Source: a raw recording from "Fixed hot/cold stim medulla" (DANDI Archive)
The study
The authors image live larval zebrafish by two-photon microscopy while the water flowing past is warmed and cooled, to ask how medulla neurons represent hot and cold. Planes through the hindbrain are recorded one after another, each during its own run of the same roughly 18 min temperature sequence.

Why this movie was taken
It is one recording of many, not chosen for what it shows: fish 90, 5 days post fertilisation, nac -/-, Elavl3-H2B:GCaMP6s, plane index 0, aimed at the medulla; neighbouring regions may be included. Each small spot is a neuronal nucleus, brighter when its neuron is active. Single grey panel, 0-1068 s, 171 frames, each a 6.3 s average (15 raw frames), so faster changes are blurred. Pixels 0.893 µm (field about 400 µm); slight smoothing, fixed contrast, gamma 0.75, no motion or bleaching correction; focus can drift and orientation may be rotated or mirrored. Approximate temperatures: 24.6 °C at start; cooling 33-79 s to 18.8; warming 79-103 s to 24.5 and, with a dip at 168-195 s, 137-225 s to 32.9; cooling 309-416 s to 18.5; warming 498-542 s to 24.5 and 624-663 s to 31.4; cooling 737-810 s to 25.8 and 870-926 s to 18.4; warming 972-1010 s to 27.6; cooling to 25.1 by 1053 s; warming to 28.3 at the end.

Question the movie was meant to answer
Does nuclear fluorescence in this plane change with water temperature, and if so, where and when?

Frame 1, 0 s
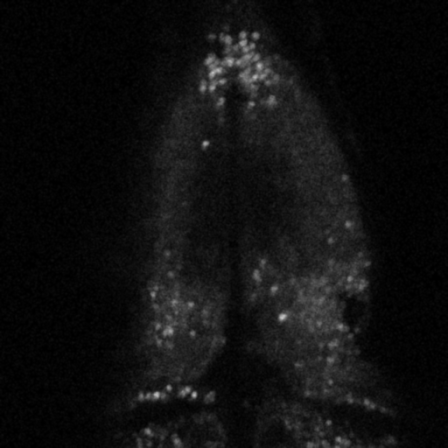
The hindbrain of this 5-day larva is seen here at 24.6 °C, before any temperature change. The pointed end is probably the caudal medulla near the spinal cord. The dark midline cleft and its wide triangular opening fit the fourth ventricle, and the thin rows of nuclei beyond it probably belong to the cerebellum or its border.

In larval zebrafish, trigeminal and other somatosensory neurons detect skin temperature, partly through TRP channels, and send glutamatergic input into the hindbrain. Circuits there are known to turn heating and cooling into persistent or transient activity that adjusts swimming. H2B holds GCaMP6s in the nucleus, so calcium entering with spiking reports activity there with a slow rise and decay.

At rest the signal is uneven. A dense caudal cluster straddling the midline, scattered lateral nuclei, a few medial ones and the rostral rows are bright, while much of the tissue between, likely including neuropil and quiet or poorly labelled cells, is dim. One frame cannot separate ongoing firing from high indicator expression. Cooling, then heating, will test which neurons follow temperature, prefer one direction or ignore it. Reversibility and repetition matter, because warmth can itself alter indicator brightness and focus can drift.

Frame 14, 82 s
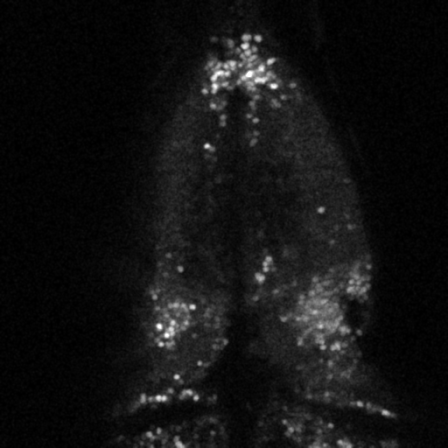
Cooling by about 6 °C recruits neurons on both sides of the hindbrain. Activity is patchy and little changed until cooling starts. By 57 s the two lateral groups near the wide, probably rostral, end are brighter, and by 82 s, when the water has just passed its coldest point, one has about doubled its signal and the other has gained about two thirds. The caudal cluster brightens by half, and paired strings of nuclei emerge beside the midline. A small paramedian group brightens mainly after 69 s, so it could follow sustained cold or the onset of rewarming. Nuclei along the ventricular edge and the midline cleft hardly change.

One medial nucleus, steadily bright earlier, fades after 57 s, perhaps because cold withdraws its drive. The gradual rises fit accumulating cold-driven input plus slow nuclear calcium.

A direct temperature effect on GCaMP should act broadly, yet the diffuse lateral tissue brightens only by about a tenth. Focus drift is harder to dismiss, because some nuclei appear or vanish and the caudal pattern shifts. Reversal on warming will help separate these.

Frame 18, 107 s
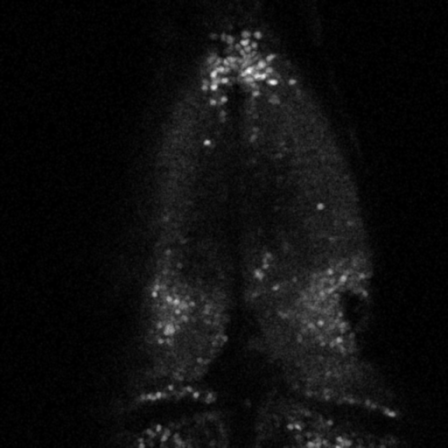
Rewarming to about 24.5 °C withdraws the cold-recruited activity, so much of that response was reversible. Both lateral groups lose about a third of their signal from 82 to 107 s, and within one of them the brightest nuclei fall first. The paired strings beside the midline also weaken. The small paramedian group holds until about 94–101 s, then drops clearly by 107 s. Having risen late too, it probably integrates cold input or responds briefly to the turn toward warming; it does not simply encode warmth. Slow nuclear calcium clearance means firing may have fallen before the signal did.

The caudal cluster dims as well, giving back more than half of what it gained in the cold. It therefore follows cold too, on top of a steady signal that could be persistent activity or high indicator expression. The medial nucleus that faded in the cold has not yet recovered.

Reversal does not fully exclude focus change, since temperature itself can move tissue: the tissue shifts slightly, and some lateral and rostral nuclei are replaced by others. Still, the late paramedian response and the opposite behaviour of the medial nucleus favour real activity over a common artefact.

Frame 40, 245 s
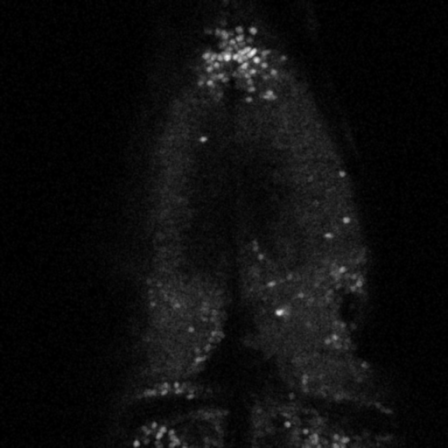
Heating quiets the lateral hindbrain groups. They had dimmed further by 132 s at about 24.5 °C. At 151 s, shortly after warming began, a compact cluster on one side is about a quarter brighter, and opposite it the band near the lateral edge brightens while the main group there does not. This could be a brief response to heating onset. Both fade from 176 s and are largely quiet by 201–245 s, so these neurons do not sustain activity with heat; lost cool drive, adaptation or heat-driven inhibition could explain the decline.

One medial nucleus is bright by 132 s, before heating, and stays bright in hot water. It may be the neuron that faded in the cold, now released. Most of its return falls in a single step between 126 and 132 s, just after an abrupt movement that blurred the tissue, and it dips again near 157 s, so part of the change may be the nucleus leaving and re-entering the plane.

The paramedian group is bright again at 132 s, absent at 151 s and partly back at 201 s, so my cold-integration reading now looks weak. The caudal cluster brightens to 138 s, then dims by about a third to 182 s as the water heats, so it too loses drive with warmth. Nuclei along the ventricular edge and lateral margin emerge, and a changed focal plane probably contributes.

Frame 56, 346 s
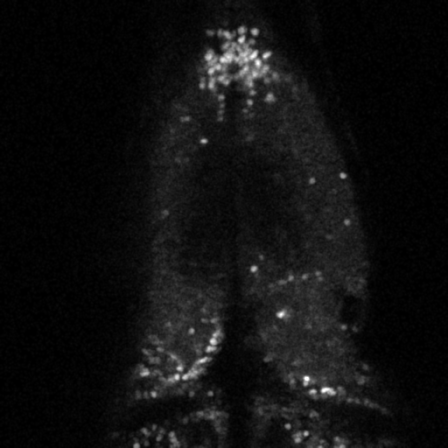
Falling temperature appears to recruit rostral hindbrain neurons while the water is still warm, near 28 °C by 346 s. Nuclei along the ventricular edge on one side are visible but modest at 314–327 s, then nearly double in place by 346 s, as do the adjoining lateral rows, with part of the opposite rostral rim rising too. If this is firing, these neurons probably signal cooling or relief from heat rather than absolute cold, with slow nuclear calcium delaying the signal.

The caudal cluster had already climbed by about a third between 226 and 302 s in steadily hot water, perhaps recovering from inhibition at heating onset, and it keeps climbing as cooling starts. Paired midline strings extend from it at 327–346 s, much as they did during the first cooling. That repetition supports a temperature link, but thermally driven focal shifts could repeat too: the caudal pattern rearranges, and the rostral rows were also already changing by 295 s in steady heat.

The lateral-edge nuclei beside the dark cavity, active during heat, fade from about 314 s, while the bright medial nucleus holds. The diffuse tissue does not brighten, arguing against a general indicator effect.

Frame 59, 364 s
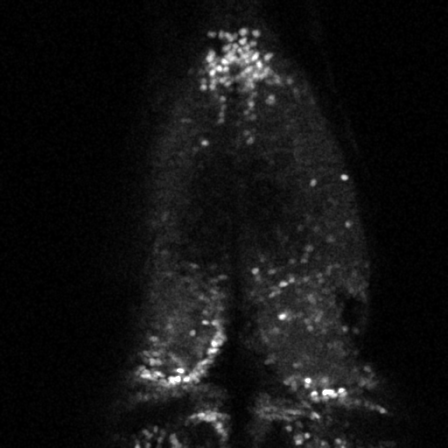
Continued cooling, from about 27.5 to 25 °C, recruits a wide set of rostral hindbrain neurons on both sides of the midline. The ventricular-edge arc and the rows at the rostral rim on both sides brighten by two thirds or more between 346 and 364 s, in place and frame by frame. An isolated nucleus beside the arc switches on from near background after 352 s, scattered nuclei along the midline cleft are clear by 364 s, and an oblique row across the midline strengthens as a second row appears next to it. The first cooling left the arc, the rims and the cleft almost silent, so these are largely newly recruited neurons. As the water is only now back at its starting temperature, their drive is probably falling temperature or relief from heat rather than absolute cold.

Focus remains a rival explanation for some cells. Small nuclei beyond the arc largely vanish between 346 and 352 s, probably too fast for nuclear calcium clearance alone, and the tissue slides slightly. The steady growth of the same arc nuclei is harder to explain that way, and the bright medial nucleus opposite changes little. The caudal cluster gains about a seventh, and one midline string extends further rostrally.

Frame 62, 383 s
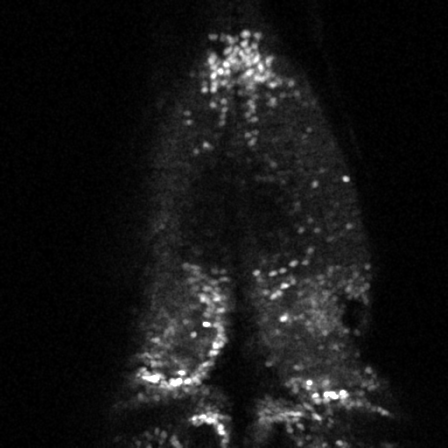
Cooling past the starting temperature, to roughly 23 °C by 383 s, is probably drawing more rostral hindbrain neurons into activity. On one side, nuclei along the midline cleft, caudal to the ventricular arc, more than double in place from 364 to 383 s, and the isolated nucleus beside the arc reaches a bright plateau. Opposite, the second oblique row fills in, and the lateral group beside the dark cavity brightens, including its haze, probably out-of-focus nuclei since GCaMP is nuclear. That lateral group also rose in the first cooling; the cleft neurons did not.

The steady rise suits accumulating calcium from ongoing drive, and because the arc's brightest nuclei and the bright medial nucleus change little, global dimming or brightening of the indicator is unlikely. Recruitment began above baseline, so falling temperature probably contributes, but absolute cold could now add to it.

Beyond the rostral border, the rows lining the midline brighten strongly, so recruitment extends into the neighbouring region. Some focal drift persists: faint nuclei appear near the caudal cluster from 377 s while a ring of nuclei farther beyond the border fades.

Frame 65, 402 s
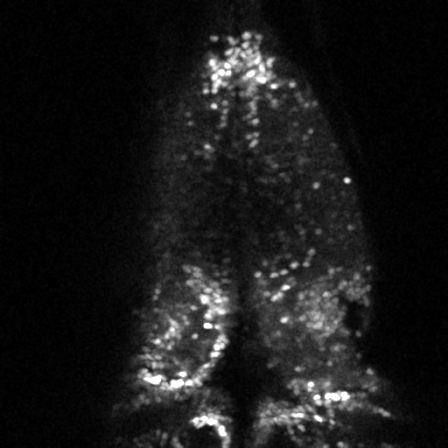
Falling below the starting temperature, from about 23 to 20.5 °C, now drives the lateral hindbrain groups on both sides. Beside the dark cavity, the earlier haze strengthens and resolves into many nuclei by 402 s; opposite, a compact lateral cluster brightens stepwise from 390 s. Both gain more than half again in under 20 s. The first cooling recruited similar lateral areas near 21–22 °C. Cooling is about equally fast both times, yet here these groups brighten strongly only after more than a minute of it, so they probably depend more on absolute cold than on rate, although slow integration of cooling could also delay them.

Midline-cleft neurons keep brightening by nearly half, whereas the oblique rows and arc, recruited earlier, now gain only slowly, suggesting different thresholds or saturation. The bright medial nucleus on the cavity side dims modestly, perhaps losing drive in the cold.

Faint nuclei appear across the caudal medulla at 396–402 s, and the diffuse tissue around them brightens slightly. They could be newly active cells or cells brought in by focal drift. Drift alone explains the gradual, bilateral lateral rise less well.

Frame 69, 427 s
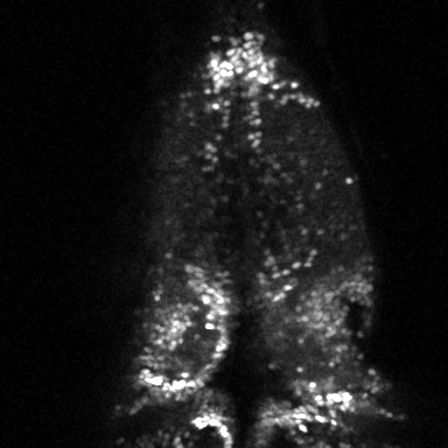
Reaching and holding about 18.5 °C keeps cold-recruited neurons active, but the two lateral groups now run at different paces. The compact lateral cluster opposite the dark cavity keeps brightening and gains nuclei through 427 s, after cooling stops at 416 s. That favours absolute cold over cooling rate, though slow nuclear calcium could carry a rise this briefly past the ramp. The cavity-side group has nearly reached a plateau, adding only about a tenth from 408 to 427 s. The arc, the midline-cleft neurons and the rostral rims have also stopped growing by 421 s, as if their drive depended on the ramp or had saturated.

The cavity-side medial nucleus fades stepwise from 408 s and is nearly gone by 427 s, while the bright nucleus beside the arc holds. If it is the cell that faded in the first cooling, this repetition supports withdrawal of drive in cold.

Closer to the caudal cluster, a lateral row strengthens mainly by 415 s and paramedian nuclei become more numerous. Some of this may be focal change: the tissue shifts near 415 s, faint nuclei emerge across the medulla, and one near the oblique rows changes shape. The medial fade could share that cause.

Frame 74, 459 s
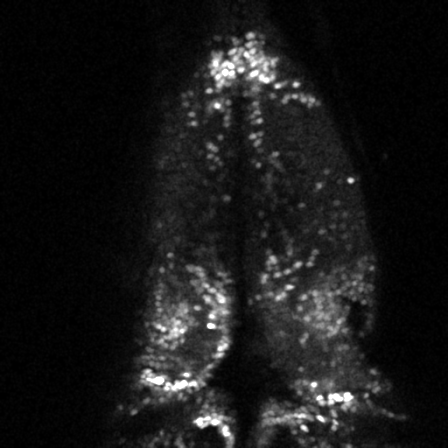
Steady cold at about 18.5 °C is keeping both lateral hindbrain groups active. They peak together near 440 s and have eased by only about an eighth at 459 s, some 43 s after cooling stopped. Nuclear GCaMP3 in zebrafish loses half its signal in about 2 s after a short burst (PMC4244806), and even a slower nuclear GCaMP6s should have largely cleared by then, so ongoing cold-dependent drive is likely. The divergence I described at 427 s was one of timing, since both groups end near the same fraction of their peak.

Neurons along the midline cleft lose about a quarter of their signal between 427 and 459 s, and the rows beyond the rostral border a similar share, perhaps adapting, while the bright nucleus beside the arc holds. But between 440 and 446 s the lateral cluster's pattern rearranges, a nucleus near the cleft abruptly dims, a small pair appears opposite, and faint medullary nuclei thin out as others emerge near the caudal cluster. Such simultaneous replacement points to a small focal shift, so cell-by-cell comparisons across it are unsafe. The cavity-side medial nucleus stays faint, still consistent with lost drive in the cold.

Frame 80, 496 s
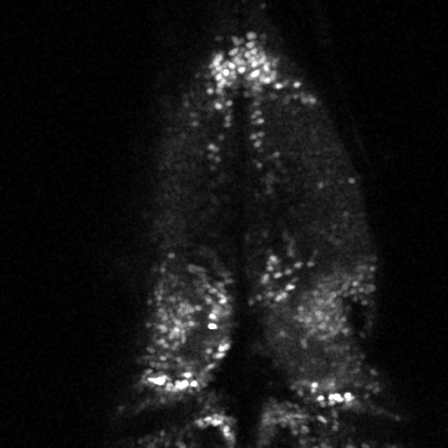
Sustained cold at about 18.5 °C is still driving both lateral hindbrain groups at 496 s, 80 s after cooling stopped and just before rewarming. That is much longer than nuclear calcium should take to clear, so these neurons probably encode absolute cold, but they adapt: both have lost about a quarter of their peak signal since 440 s. Opposite the dark cavity, individual nuclei sharpen and brighten around 471–477 s, and activity then looks more spread out, without the group shutting down. The cavity-side group stays bright but hazier.

Neurons along the midline cleft weaken faster, to about half their peak, and so do the rows beyond the rostral border, while the rostral rims and oblique rows decline more mildly and the bright nucleus beside the arc holds. This graded fade could be adaptation, strongest in cells more sensitive to falling temperature.

Slow focal drift is a good explanation for part of it. Faint medullary nuclei thin out, a lateral medullary nucleus dims mainly after 484 s, and a gap opens in the ventricular arc, all at constant temperature. Rewarming should now test the lateral groups.

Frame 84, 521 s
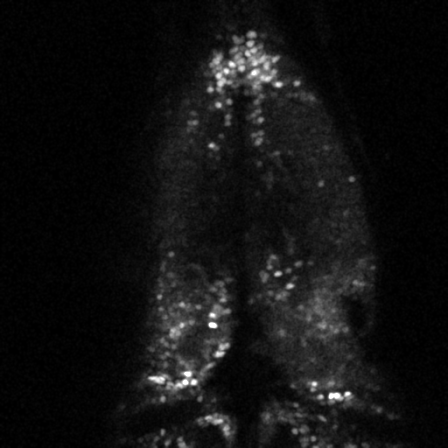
Rewarming from about 18.5 to 21.5 °C is withdrawing activity from both lateral hindbrain groups, repeating the first rewarming and supporting a real cold response. The cluster opposite the dark cavity is still strong at 503-509 s, thins by 515 s and is reduced to scattered nuclei by 521 s; the cavity-side group fades over the same period into a weaker haze. Because nuclear calcium clears slowly, drive probably fell soon after warming began, while the water was still colder than at the start. That fits a steep dependence on absolute cold, possibly with added inhibition by warming.

Several neurons in the oblique rows also dim, but two there and the bright nucleus beside the arc hold, so neither bleaching nor a uniform indicator effect explains the loss. The cavity-side medial nucleus has not clearly returned.

The sharpest step, between 515 and 521 s, coincides with nuclei emerging beyond the rostral border and part of the arc weakening, so a focal shift probably exaggerates the decline.

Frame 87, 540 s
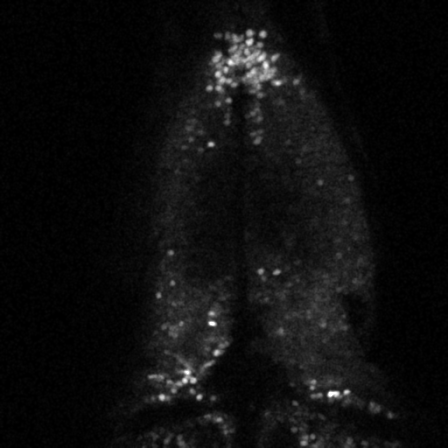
Warming back to about 24 °C is withdrawing most of the remaining cold-driven activity from the rostral hindbrain. Both lateral groups dim stepwise from 521 to 540 s, leaving scattered nuclei and weak haze, and neurons along the midline cleft and in the oblique rows fade with them. This graded, bilateral loss fits falling cold drive followed by slow nuclear calcium clearance.

The bright nucleus beside the arc holds, so it is not simply tracking temperature. Of the two oblique-row nuclei I described as holding, only one does; the other is almost gone by 540 s. A nucleus next to the survivor emerges from haze at 534-540 s. Warming may have released it from suppression, but a focus change could equally have revealed it.

That alternative is serious: streak-like structures sharpen beside the arc from 534 s, faint medullary structures vanish, and the caudal cluster gains nuclei at its tip by 540 s. The repeated reversal is convincing for the groups, less so for single cells.

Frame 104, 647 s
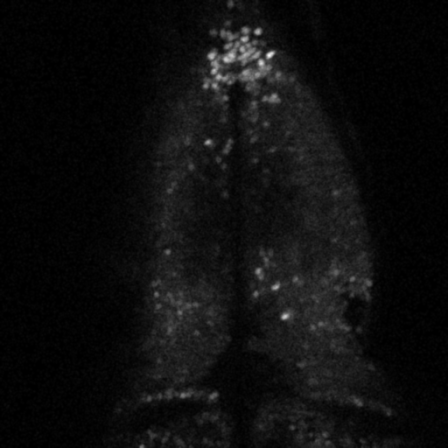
Return to about 24.5 °C lets the cavity-side medial neuron recover. Its nucleus is faint at 559 s, clearer by 578 s, and brightens in place through 609-628 s, before heating could have acted, and is bright at 647 s as the water passes about 28.5 °C. The first cycle showed the same order, so release from cold suppression is the likely start, with warmth perhaps adding drive.

The bright nucleus beside the ventricular arc holds until 547 s, nearly 50 s after rewarming began, then loses most of its signal by 565 s; the arc fades with it and is mostly gone by 609 s. This neuron may keep its cold drive long after the lateral groups lose theirs, or leave the plane.

The lateral groups bottom out near 547–565 s, then partly regain signal at 578–622 s in steady 25 °C water, by nearly half on the cavity side, before fading again as heating begins. They seem to undershoot after rewarming and settle at a modest level. They show no heat recruitment.

Focus certainly moves. At both 578 and 647 s the midline strings break up and a similar set of nuclei appears near the oblique rows, although water is steady at 578 s. One oblique-row nucleus is much brighter at 647 s, but it appears with that abrupt shift, so it is only a weak candidate for a heating response.

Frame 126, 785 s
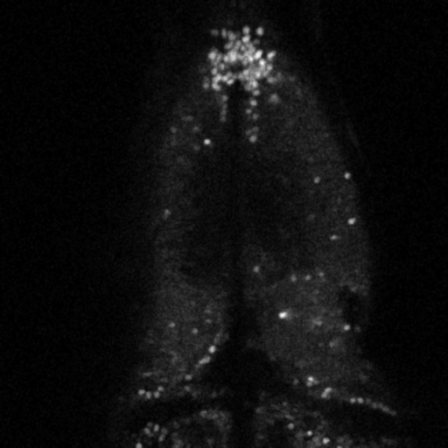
Cooling from steady heat again appears to recruit ventricular-edge neurons while the water is still warm. The arc is faint at 741-760 s, then several of its nuclei are bright by 785 s, near 28 °C, as in the previous cooling, though the response is so far weaker than at that temperature before. That repetition favours sensitivity to falling temperature over absolute cold, but lateral medullary nuclei emerge in the same step, so a repeated focal shift remains possible.

The caudal cluster dims as the water heats, then climbs by nearly a third between 678 and 741 s in steady heat, repeating its slow rise during the first hot period. It may recover gradually from heat-driven inhibition. The paired midline strings strengthen with it by 741 s, too soon after cooling began at 737 s to be driven by it.

Nuclei at the lateral edge next to the dark cavity come and go between 653 and 735 s in hot water and are weak by 741 s; such flicker suits brief activity or small focal movements better than a sustained heat response. The cavity-side medial nucleus stays bright through 785 s, fitting loss of drive only in colder water.

The oblique-row nucleus I called a candidate heating response is already weak at 672 s; it was transient or left the plane, along with nearby medullary nuclei.

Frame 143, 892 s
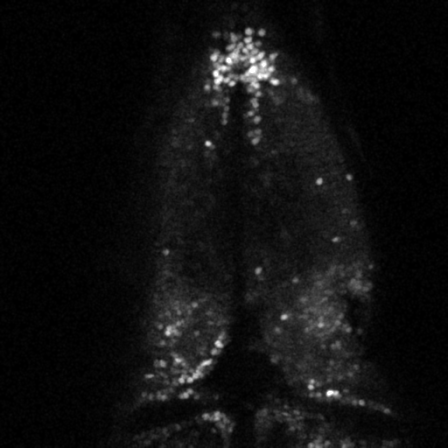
Cooling from heat recruits both lateral hindbrain groups modestly while the water is near its starting temperature. Nuclei and haze there brighten by 804 s, near 26 °C, and keep rising slowly as cooling slackens to a drift from 25.8 to 24.5 °C, with the group opposite the cavity gaining bright nuclei through 854 s. Their level at 842–867 s matches that at the start of the recording at 24.6 °C and is only about a fifth to a third above the plateau reached after the previous rewarming. A graded dependence on absolute temperature therefore explains most of it, with at most a modest addition from recent heat. The second cooling step, to about 22 °C by 892 s, has so far added little beyond more haze beside the cavity.

The ventricular arc fills in far more strikingly, tripling from 785 s to a peak around 836-848 s, after the fast ramp ends, then easing during the slow drift. It hardly responded in the first cooling, so prior heat or the size of the temperature fall probably matters for these neurons.

The cavity-side medial nucleus holds through 880 s and weakens only from 886 s, as the water drops below 24 °C, so its loss does follow colder water. Medullary nuclei near the caudal cluster that appear only at 842 s show that focus still shifts, but the lateral rise persists across that shift.

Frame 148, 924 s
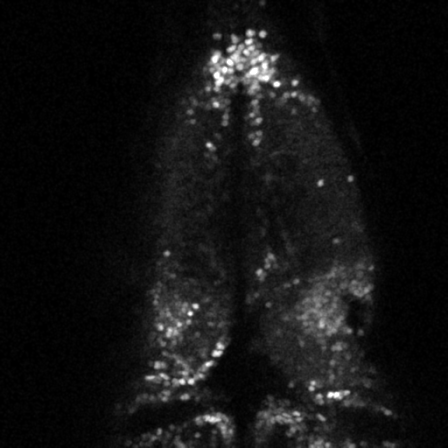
Cooling from about 22 to 19 °C now drives the lateral hindbrain activity well beyond its level in milder water. Beside the dark cavity, the group brightens and becomes denser from 892 to 924 s, by about half. In the opposite cluster one nucleus strengthens from 898 s, then its neighbour by 911 s, and the whole cluster gains about as much. The steep rise below 22 °C repeats the two earlier coolings and points to absolute cold or renewed cooling as the main drive.

The cavity-side medial nucleus fades in place over successive frames and is almost gone by 917-924 s, the third loss during cooling, which strengthens the case for withdrawn drive.

The ventricular arc also strengthens again, by about 40% to 917 s, and the rostral rims with it, so renewed cooling re-drives neurons that had been easing during the slow drift. The caudal cluster brightens steadily too.

Near the caudal cluster, a lateral row emerges gradually from 905 s, near 21 °C, much as it did late in the second cooling; paramedian nuclei appear mainly at 924 s. These could be neurons recruited by deeper cold, but streaks sharpening beside the paramedian nuclei and other lateral medullary nuclei fading suggest that a repeatable focal shift contributes.

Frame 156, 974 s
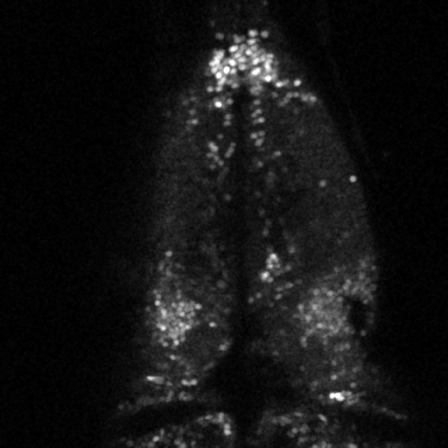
Steady cold near 18.4 °C keeps both lateral hindbrain groups active for nearly 50 s after cooling ends, as in the second cold period. That outlasts the expected clearance of nuclear calcium, so drive related to absolute cold probably continues. Opposite the dark cavity, the cluster gains nuclei and becomes denser to about 942 s, then holds; the cavity-side group peaks with it and dims modestly. Rewarming began only at 972 s, too late to explain either trend.

The bright nucleus beside the arc switches on after 924 s and climbs to 961 s, much later in the cooling than last time. The midline-cleft neurons barely respond, reaching about a fifth of their second-cooling level at the same temperature, although the caudal cluster and lateral groups come close to theirs. The uninterrupted fall from 32 °C evidently recruited cleft neurons that this stepwise fall does not.

Ventricular-arc neurons fade from 930 s, first near the midline, until little of the arc remains, having also thinned during the previous hold. This could be adaptation in cells favouring falling temperature.

A focal shift contributes to some of this. As the arc drops between 924 and 930 s, paramedian nuclei brighten nearer the caudal cluster and small nuclei near the oblique rows become distinct, so individual gains and losses remain uncertain.

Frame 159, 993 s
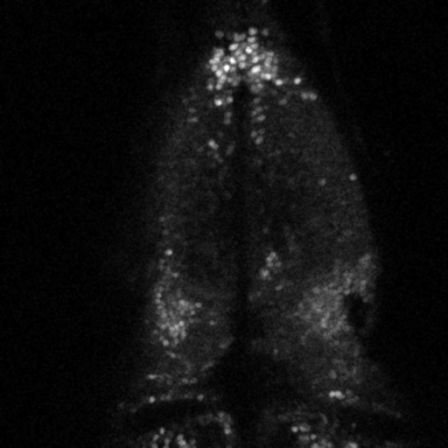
Rewarming from 18.4 to about 22.5 °C is again withdrawing the cold-driven activity of both lateral hindbrain groups, the third such reversal. The cluster opposite the dark cavity stays strong through 986 s, then its nuclei drop sharply by 993 s, while the cavity-side group softens gradually into haze. As slow nuclear calcium delays the signal, drive probably fell soon after warming began. The remaining ventricular-arc nuclei fade stepwise from 980 s, and neurons in the oblique rows weaken, mostly by 993 s. The bright nucleus beside the arc now fades with them, whereas it outlasted the previous rewarming. The cavity-side medial nucleus has not clearly returned, in keeping with its slow recovery last time.

The caudal cluster dims as well, by about a quarter from 974 to 993 s, so it shares the cold response and cannot serve as a stable reference. The diffuse medulla falls less than the lateral groups, which argues against a purely uniform change in indicator brightness.

The abrupt final step is only partly physiological. Between 986 and 993 s bright nuclei replace others beyond the rostral border, paramedian nuclei near the caudal cluster weaken, and streaks sharpen rostrally, all pointing to a focal shift. A similar shift came about 20 s into the second rewarming, so warming itself probably moves the tissue, and repetition alone cannot separate firing from displacement.

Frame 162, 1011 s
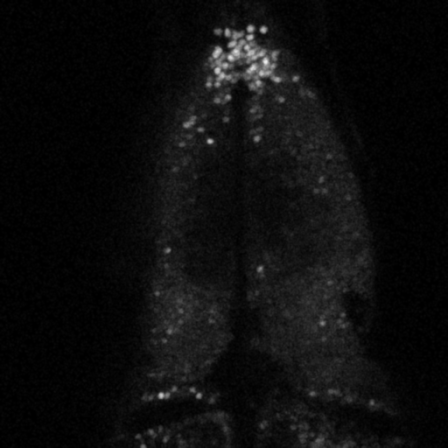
Rewarming from about 22.5 to 27.6 °C silences most of what remained of the lateral cold response. Both lateral groups fall stepwise to less than half from 993 to 1011 s, leaving scattered nuclei in weak haze. The drop I called abrupt at 993 s was only part of a longer, graded loss, which fits withdrawn drive followed by slow nuclear calcium clearance. At 1011 s they are about as quiet as they were near 28 °C on the way down, and near 26 °C they pass through a level close to that seen during the last cooling, so their signal mainly follows temperature itself, with little sign here that they compare water with its recent history.

The oblique row on the cavity side also fades, except for one nucleus that persists, much as in the second rewarming. One nucleus beside the dark cavity stands out and holds as the group fades. The caudal cluster settles at about two thirds of its cold level.

A lateral row near the caudal cluster emerges from 999 s. It could be recruited by warmth, but the ventricular outline changes and nuclei beyond the rostral border are replaced, so a shifting plane probably exaggerates both gains and losses.

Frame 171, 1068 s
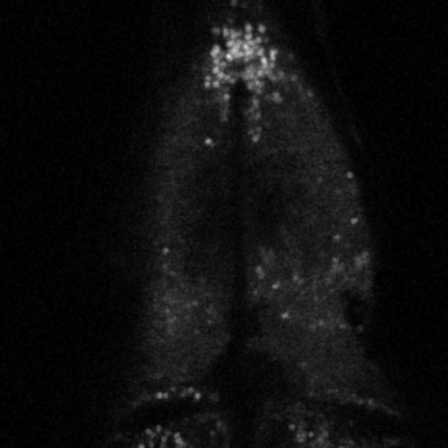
Cooling of only about 2–3 °C probably re-engages the lateral hindbrain groups. The band around the dark cavity is quiet through 1030 s, bright by 1043 s near 26 °C, and fades from about 1055 s, after warming resumes. The opposite group rises by a similar fraction, slightly later. Both reach only the modest level they held in the earlier 25 °C plateau, well below their response to 18 °C water, so a graded dependence on temperature explains this without a special signal for recent warmth. The ventricular arc does not respond to so small a fall.

The plane also moves. The paramedian group beside the cleft appears at 1030 s, is nearly gone at 1043-1055 s, and partly returns at 1068 s, while streaks and nuclei beyond the rostral border change in step. It alternated with the lateral band during the first heating too, so displacement probably inflates both signals.

Two medial cavity-side nuclei emerge by 1030 s and persist across these shifts; one is probably the cold-suppressed neuron recovering, slowly as before. The lateral row near the caudal cluster fades by 1043 s and stays absent at 28 °C, so my suggestion that warmth recruited it looks weak.

